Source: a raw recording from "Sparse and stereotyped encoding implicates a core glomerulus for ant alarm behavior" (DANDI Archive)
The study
The authors image odour-evoked calcium signals in the antennal lobe, the first smell centre of the brain, of living clonal raider ants (Ooceraea biroi). They ask how alarm pheromones are represented across glomeruli and how alike this is between individuals. Alarm pheromones, general odorants and a paraffin oil control were tested.

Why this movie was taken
It is one of many recordings, from the unilateral alarm pheromone set. A worker 97-104 days into adulthood received 48% 4-methyl-3-heptanone, an alarm pheromone, from 2.3 to 7.3 s. Olfactory sensory neurons express GCaMP6s (ObirOrco-QF2, 15xQUAS-GCaMP6s; brighter when calcium rises); their axons end in the glomeruli. Right antennal lobe; up is lateral, right anterior, but the picture may be rotated or mirrored. Left panel: fluorescence, dim planes brightened. Right panel: largest dF/F among planes against the first two volumes, black 0% or less to white +322%; falls are not shown, and movement or depth drift can cause speckle, patches or bright edges. Each frame projects 8 of 33 planes (35-140 µm deep, 15 µm apart), so depth is lost. 40 volumes, about 1.2 s apart, 0-47.18 s; 0.385 µm per pixel. Sideways shifts were corrected per plane; bleaching was not.

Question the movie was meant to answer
Does fluorescence in the antennal lobe change around the odour presentation, and if so where, when and for how long?

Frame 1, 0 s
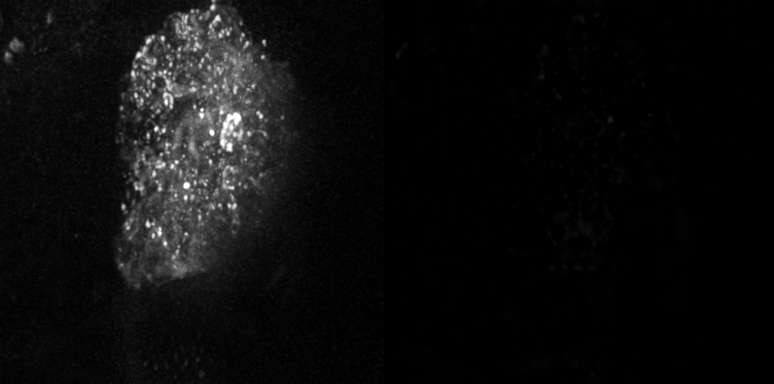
The antennal lobe receives the axons of olfactory sensory neurons from the antenna. In insects, neurons expressing the same odorant receptor typically converge on one glomerulus, where they synapse onto projection neurons and local interneurons; this ant has roughly 500 glomeruli. An odorant that opens a receptor–Orco channel makes the neuron fire, and calcium enters its terminals to drive transmitter release. GCaMP6s sits only in the Orco-positive sensory neurons, so the movie reports the input to the lobe, not its processed output. The test is whether 4-methyl-3-heptanone, arriving at 2.3 s, recruits a few glomeruli or many, and for how long.

At 0 s the lobe is at rest, before the pheromone. Resting GCaMP6s outlines it as an elongated mass of diffuse neuropil studded with bright puncta and one compact bright cluster. The puncta may be axon varicosities, indicator-rich aggregates or autofluorescent granules; their brightness alone does not show activity, because it also depends on how much indicator is present. The dF/F map is nearly black, as expected, since this volume forms half of its own baseline. It therefore cannot rule out steady spontaneous firing; the faint flecks are probably noise or slight movement.

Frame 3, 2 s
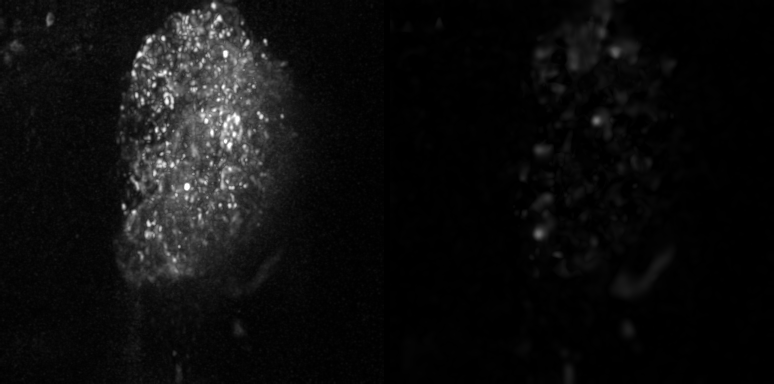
The brain seems to have shifted in depth just as the odour valve opened, so this volume, nominally about 0.1 s after opening, does not yet show a clear sensory response. At 1 s the lobe still matched its resting pattern, as it must because that volume is half of the baseline. Now the compact bright cluster has dimmed slightly and lost some of its puncta, other puncta have appeared or vanished, and a curved strand and small bodies outside the lobe have brightened. Sensory terminals firing in a few glomeruli would not change all of these together, but tissue sliding through the imaging planes would. A comparable shift at the same moment occurs in most other pheromone recordings in this set, so the switch in airflow may jolt the ant or trigger a reflex; early settling is also possible, and the pheromone need not have reached the antenna.

The rounded dF/F spots along one edge and in the upper lobe could include early calcium entry into sensory terminals, but most are modest and scattered. Their sudden appearance is partly built in, since this is the first volume outside the two-volume baseline. A genuine glomerular response should stay in place and rise over the next volumes, since GCaMP6s takes several hundred milliseconds to brighten.

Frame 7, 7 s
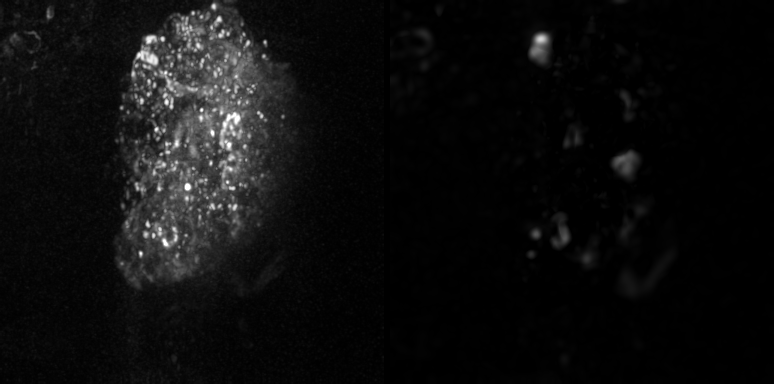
Sensory neurons have probably begun responding to the pheromone, as calcium signal rises in a few compact, glomerulus-sized patches rather than across the lobe. A two-part patch at the lobe's edge appears by about 5 s, then strengthens and stays in place; it may be two neighbouring glomeruli, or one seen at two depths. A second patch on the opposite side appears by 6 s and is stronger at 7 s, while an arc in the lower lobe sharpens by 7 s, perhaps terminals concentrated in a glomerular rim. The 2–3 s lag after valve opening probably includes odour delivery; in a similar preparation the first five volumes are treated as preceding most responses (PMC11265976). The staggered onsets could reflect receptors of differing sensitivity as concentration climbs.

Most of the spots seen at 2 s failed to grow and faded, so they were mainly movement. At 7 s the tissue lies closer to its resting position: the speckle clears and the bright cluster is sharp again, yet all three patches remain. That makes depth a poor explanation for them, although the strand outside the lobe faintly returns. Another recording of the same ant and odour shows patches in the same three places, with the edge patch again first, which supports real input.

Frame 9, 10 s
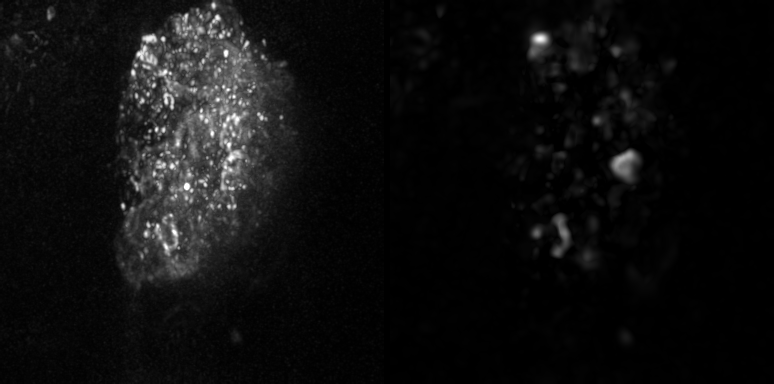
The sensory terminals in the strongest patches keep their calcium high after the valve closes at 7.3 s. The compact patch brightens by 8 s and holds at 10 s without moving, and the lower arc also strengthens and persists. GCaMP6s decays slowly, but indicator lag alone should give a decline by about 2 s after closure. More likely, odour lingers in the air line or on the antenna, or the neurons keep firing after the pulse; the movie cannot separate these.

The two-part edge patch now splits: its outer part gets brighter while the inner part fades. Two glomeruli with different time courses could do this, but so could a change in depth. The brain does seem to have shifted again at 8 s, as the strand outside the lobe fades and a small body appears beyond it. The weak speckle and broad faint areas that arise across the lobe at the same time are therefore doubtful as newly recruited glomeruli.

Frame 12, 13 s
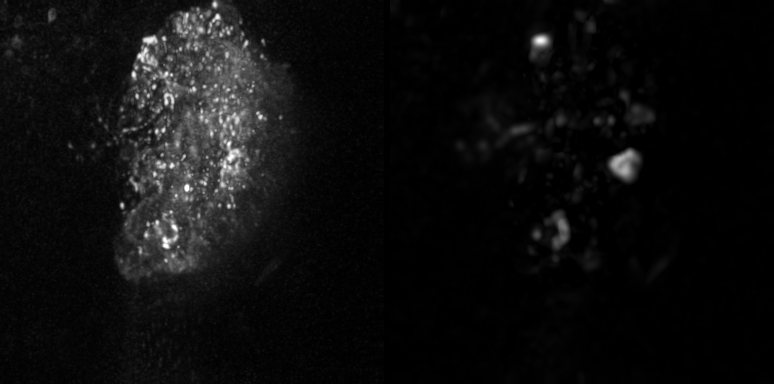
Sensory neuron terminals in the strongest patches still hold high calcium about 5.5 s after the valve closed. The compact patch stays fixed and averages about +145%, up from +120% at 10 s, and the outer part of the edge patch also persists. GCaMP6s decay alone cannot explain this, so lingering odour or continued firing becomes more likely, though still not separable. In Drosophila, some receptor-neuron axons keep raised calcium more than 5 s after an odour ends, even when suction clears residual odour (PMC5960692).

The brain probably shifted in depth again at about 12 s. A beaded strand, perhaps an axon, builds up across the lobe margin while a slender body stays in view beyond the opposite side, so the strand's dF/F is not good evidence of calcium entry. The compact patch survives this shift, which strengthens its reading as a real glomerular response. The faint upper-lobe patch fades, and so was either movement or a weak, brief input. The lower arc now curves into a partial ring in the dF/F map. In raw fluorescence an oval of bright terminals stands at the same place, absent at rest and already nearly closed by 10 s; this fits responding terminals in a glomerular rim, as in honeybees, with depth deciding how much of it is caught.

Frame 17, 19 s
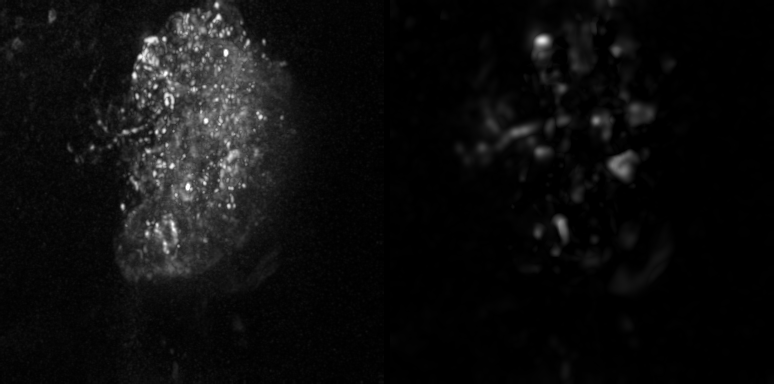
The sensory terminals in the compact patch are probably beginning to lose calcium: the patch averages about +120% at 16–17 s but under +90% at 18–19 s, about 11 s after valve closure. Odour clearing from the antenna or adaptation of the receptor neurons would fit, and bleaching may add a little. Depth also matters, because at 15 s, when much the same tissue was in view as at 19 s, the patch was barely brighter than now. Its centre and rim fade together. The outer edge patch weakens far less, so inputs may switch off at different rates.

The brain also seems to move back and forth in depth. The slender body outside the lobe and several mid-lobe spots strengthen at 15 s, fade by 17–18 s and return at 19 s, while the lower arc shortens to a bar, reopens and shortens again. Breathing, muscle or haemolymph movements could do this, though sampling every 1.2 s could disguise a faster rhythm. The changing shape of the arc is therefore mostly depth, not spreading activity, while the oval of terminals beneath it stays visible in raw fluorescence. The persistent strand suggests a slower drift as well.

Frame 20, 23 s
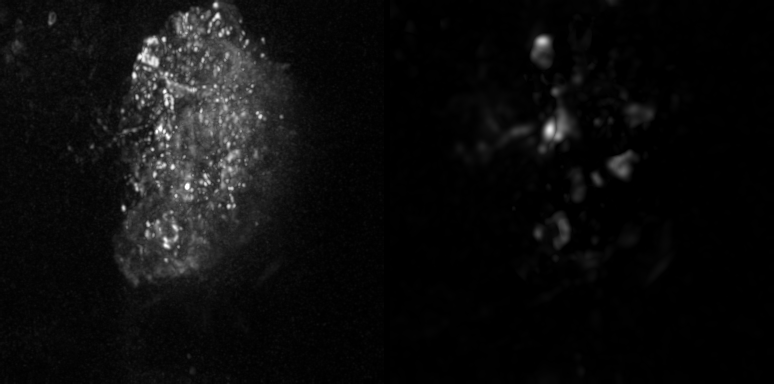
A slow drift in depth is probably bringing a bright group of axons in the mid-lobe into view, about 14–16 s after the valve closed. A spot beside the inner end of the strand brightens step by step from 19 to 22 s and stays bright at 23 s, when a broader patch next to it also strengthens; raw fluorescence shows clustered bright puncta growing there. The rise survives the depth shift at 23 s, so the back-and-forth motion alone does not explain it, and late firing remains possible. However, in another recording of the same ant bright puncta already fill this place at rest, before any odour, so a link to the pheromone is doubtful.

The compact patch is steady or slightly brighter through 22 s, at about +100%, then drops to about +60% at 23 s. The outer edge patch falls by roughly 30% in the same volume, while the inner part returns, the lower arc reopens and many mid-lobe spots vanish. The sudden drop is therefore partly depth rather than fast calcium loss, although all these patches keep clear signal in tissue that lies somewhat nearer its resting position. The inner part's earlier fading was probably mostly depth too, not a faster-decaying glomerulus.

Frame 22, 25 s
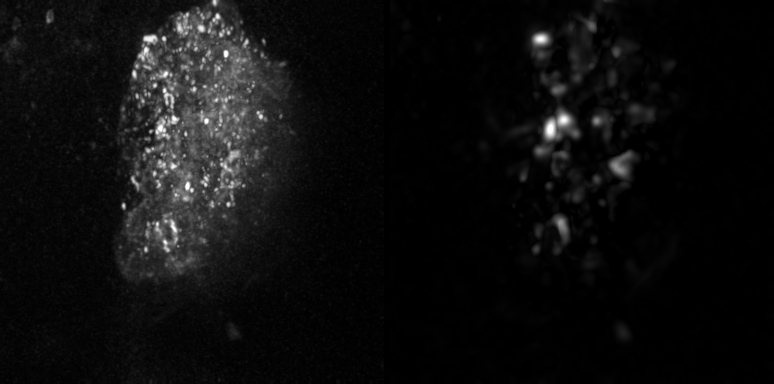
The brain has probably shifted in depth again, so the many spots that appear across the lobe between 23 and 25 s are poor evidence of newly firing sensory neurons. As they emerge, the strand at the lobe margin fades, the slender body outside disappears and a small body comes into view beyond the lower lobe. The inner part of the edge patch dims with this shift while the outer part recovers its brightness, supporting the view that its comings and goings reflect depth.

Sensory terminals in the compact patch still hold raised calcium about 18 s after the valve closed. The patch recovers to roughly +80%, a little over half its level at 13 s, so part of its drop at 23 s was depth. The mid-lobe spot brightens further, by about 40%, as the strand fades, so it is not just part of that strand, though slow drift could still explain it. Its neighbour condenses from a broad patch into a round spot and more than doubles within two volumes, more like a new slice through bright tissue than a clear calcium rise.

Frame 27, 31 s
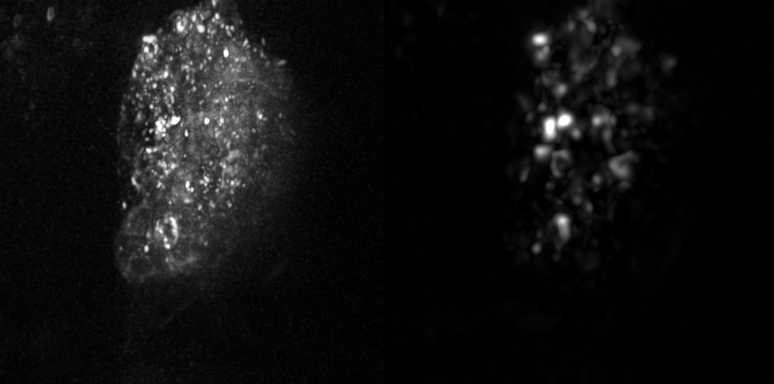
The sensory terminals in the compact patch opposite the edge patch are probably losing calcium, about 20–24 s after the valve closed, but not smoothly. The patch stays bright through 27 s, at about +90%, drops to about +60% at 28–29 s with its centre fading most, recovers to about +80% at 30 s and is hollow again at 31 s. Odour clearance or receptor adaptation would fit the slow trend; the rebound shows that part of the dip, and the hollow shape, come from a different slice through the glomerulus. The outer edge patch stays bright, so the fading is not lobe-wide.

The mid-lobe pair does the opposite. The second spot brightens further at 28 s and both then sit near the top of the display scale, so their true level cannot be followed; a smaller spot nearby rises and holds, while bright granules stand there in the raw fluorescence. Because the last of the strand fades and the small body outside vanishes as this happens, these gains are more likely bright tissue sliding into view than late firing. The inner edge part returns by 30–31 s, again consistent with depth.

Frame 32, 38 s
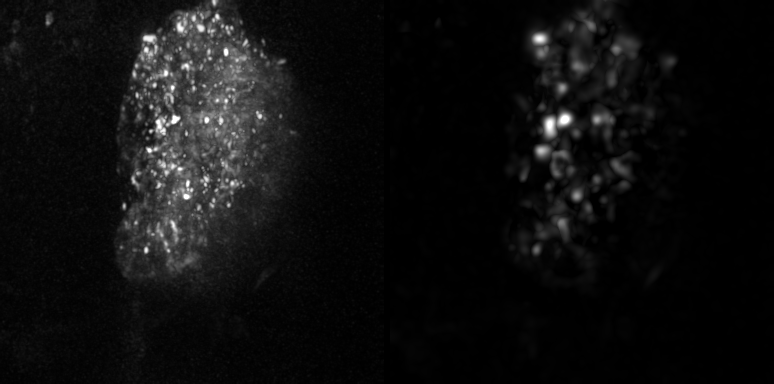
Sensory terminals in the compact patch have probably lost more calcium by 38 s, about 31 s after the valve closed, though unevenly. The patch dims at 34 s, partly recovers at 35–36 s and ends near +40%, less than a third of its level at 13 s; the lower arc fluctuates and ends somewhat dimmer. Slow odour clearance or adaptation could underlie the trend, but recoveries within a volume or two fit depth movement better.

That movement seems strongest in the lower lobe: small bodies outside it change from volume to volume, and the bright oval inside it fades in raw fluorescence by 38 s. A lower-mid-lobe spot becomes prominent only then, alongside a bright granule, so it is probably tissue moving into view.

The outer edge patch barely changes. A lasting tissue offset from the baseline volumes could contribute, but prolonged input is plausible: the same patch also stays bright in another recording of this ant with this odour, and a patch in a corresponding place outlasts the pulse in two other ants given it. With the related alcohol 4-methyl-3-heptanol this ant's edge patch returns nearly to baseline. The mid-lobe pair dims only slightly, but partly clipped display values hide small changes.

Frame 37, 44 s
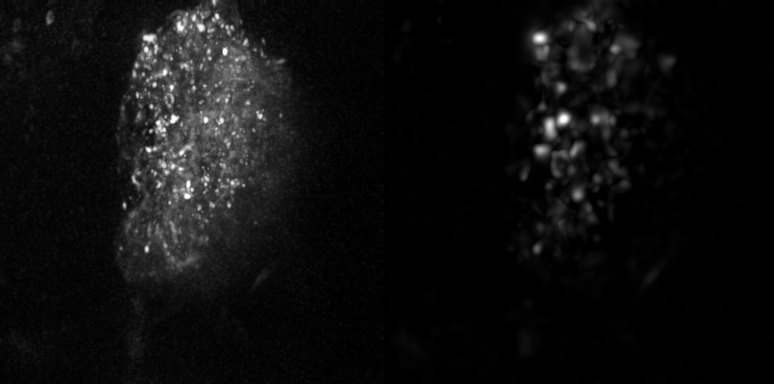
The sensory terminals show no convincing new pheromone-linked response 31–37 s after the valve closed. Instead, the compact patch keeps fading, from about +40% at 38 s to +20% at 44 s, and its raw fluorescence is at or below the resting level, so its terminals have probably lost most of their extra calcium. Signal in the outer edge patch stays nearly level. If that is all calcium, its neurons must keep firing, or odour must linger, with almost no decay; a depth offset from baseline may contribute. The mid-lobe pair is dimming slowly, one spot by about a quarter over this interval.

The lower lobe keeps moving: its largest spot strengthens at 40 and 42 s but weakens at 41 and 44 s, while a curved body outside the lobe lengthens at 39–40 s and then shrinks. The lower-mid-lobe spot dims from 40 to 42 s and returns at 44 s with its raw granule, supporting the earlier reading that it is moving tissue. The upper lobe is steadier, so the brain may be flexing, or the planes may be catching the movement at different moments.

One small mid-lobe spot beside a ring-shaped patch emerges from 39 to 41 s and persists. Late or spontaneous firing is possible, but slow drift is at least as likely.

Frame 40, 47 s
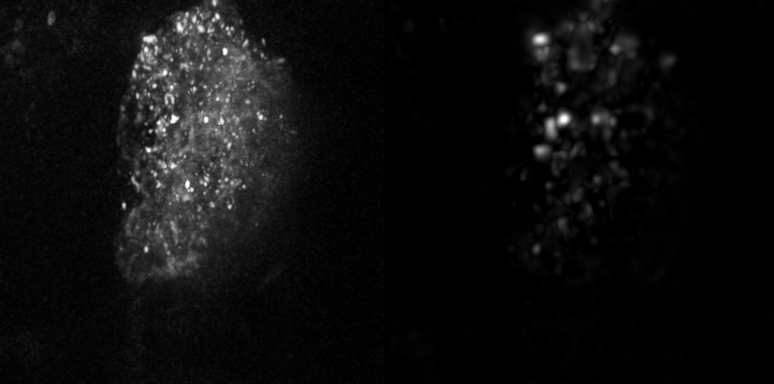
The sensory terminals add no convincing late response as the recording ends, about 40 s after the valve closed. The compact patch falls to about +13%, less than a tenth of its level at 13 s, so its input has essentially ended or become undetectable. The outer edge patch keeps nearly the same shape and level. Several mid-lobe spots dim: one of the pair loses about a sixth, a neighbour about 30%, and the small spot that emerged at 39–41 s about half, so they are not sustained responses.

The lower lobe is still moving in depth. At 45–46 s its margin becomes clearer and a broad faint area appears beside it, while the small body outside fades. By 47 s this largely reverses. The large lower-mid-lobe spot stretches, weakens and breaks up as its raw granule shrinks, so it again behaves like moving tissue rather than neurons switching off.

Overall, the best evidence for pheromone-evoked input is the few patches that arose at about 5–8 s, not a lobe-wide rise. Their places recur in another recording of this ant with the same odour. Signal outlasts the pulse, by roughly 25–35 s in the compact patch and beyond the recording in the edge patch, but prolonged firing, lingering odour and tissue offset remain mixed.

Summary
Olfactory sensory neurons carry odour signals from the antenna to glomeruli of the antennal lobe, where calcium entering their terminals drives transmitter release. GCaMP6s reports this input, not the lobe's output. At 0–1 s the lobe was at rest. At 2 s, as the odour valve opened, the brain apparently shifted in depth, causing scattered brightening that mostly faded. By about 5–8 s, terminals in a few compact, probably glomerular patches had gained calcium: an edge patch, a compact patch opposite it, and a lower arc that belongs to an oval of bright terminals. At 7 s they stood out while the tissue lay closer to its resting position. The compact patch was highest at about 13 s, after the valve closed at 7.3 s, declined unevenly from about 18 s and was nearly gone at 47 s. The outer edge patch stayed bright. Mid-lobe spots strengthened from about 19–21 s and persisted with slow dimming, probably mainly because slow drift brought bright tissue into view. Repeated depth movement continued to the end, so not every dF/F change reports neuronal firing.

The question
Yes for where and when, only partly for how long. Fluorescence changes around the odour, and the best evidence for evoked input is a few localized patches, not a lobe-wide rise; sparse responses to this odour are also reported in PMC11265976. They are absent at 0 s, arise at about 5–8 s and are clear at 10 s. Another recording of this ant with the same odour shows patches in the same three places; with the alcohol 4-methyl-3-heptanol the compact and outer edge patches recur, but not clearly the arc. The compact patch is the strongest candidate: it stays in place through several shifts, averages about +145% at 13 s, falls lastingly below half of that after about 33 s and ends near +13%. Its signal therefore outlasts the pulse by roughly 25–35 s, but true firing time is unknown. The edge patch never recovers here, and the mid-lobe spots come too late to link to odour. Depth movement, a two-volume baseline and no odourless trial here prevent firm glomerular counts or durations.

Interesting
1. The sensory input fades at different rates: the compact patch nearly disappears while the outer edge patch persists. The same contrast appears in this ant's other 4-methyl-3-heptanone recording, but with 4-methyl-3-heptanol the edge patch also returns nearly to baseline. Receptors may therefore differ in how long each compound keeps them active, or in sensitivity to lingering odour. Confidence is moderate, because a depth offset could still add to the persistence. An activity-independent reference fluorophore, a photoionization detector and antennal recordings would separate these.

2. The brain moves near valve opening and keeps moving. In five of six pheromone recordings compared, the image change at that moment is among the six largest of 39. A switch in airflow may jolt the ant or trigger a reflex, but early settling, odour and chance remain possible. Movement is fairly certain; its cause is not. Filming the mouthparts and legs during pheromone, paraffin oil and blank trials would test this.

3. Resting neuropil contains many bright puncta. Its brightest cluster dims only slightly at 2 s, is sharp again at 7 s and fades gradually by about 20 s, as another bright group emerges in the mid-lobe. In this ant's other recording that mid-lobe place is bright at rest and the first cluster is not seen, so both changes probably reflect slow depth drift. The puncta may be varicosities, indicator aggregates or autofluorescent granules; confidence in their identity is low. GCaMP-negative siblings, synaptic and lysosomal staining, and finely spaced stacks before and after each trial could resolve it.

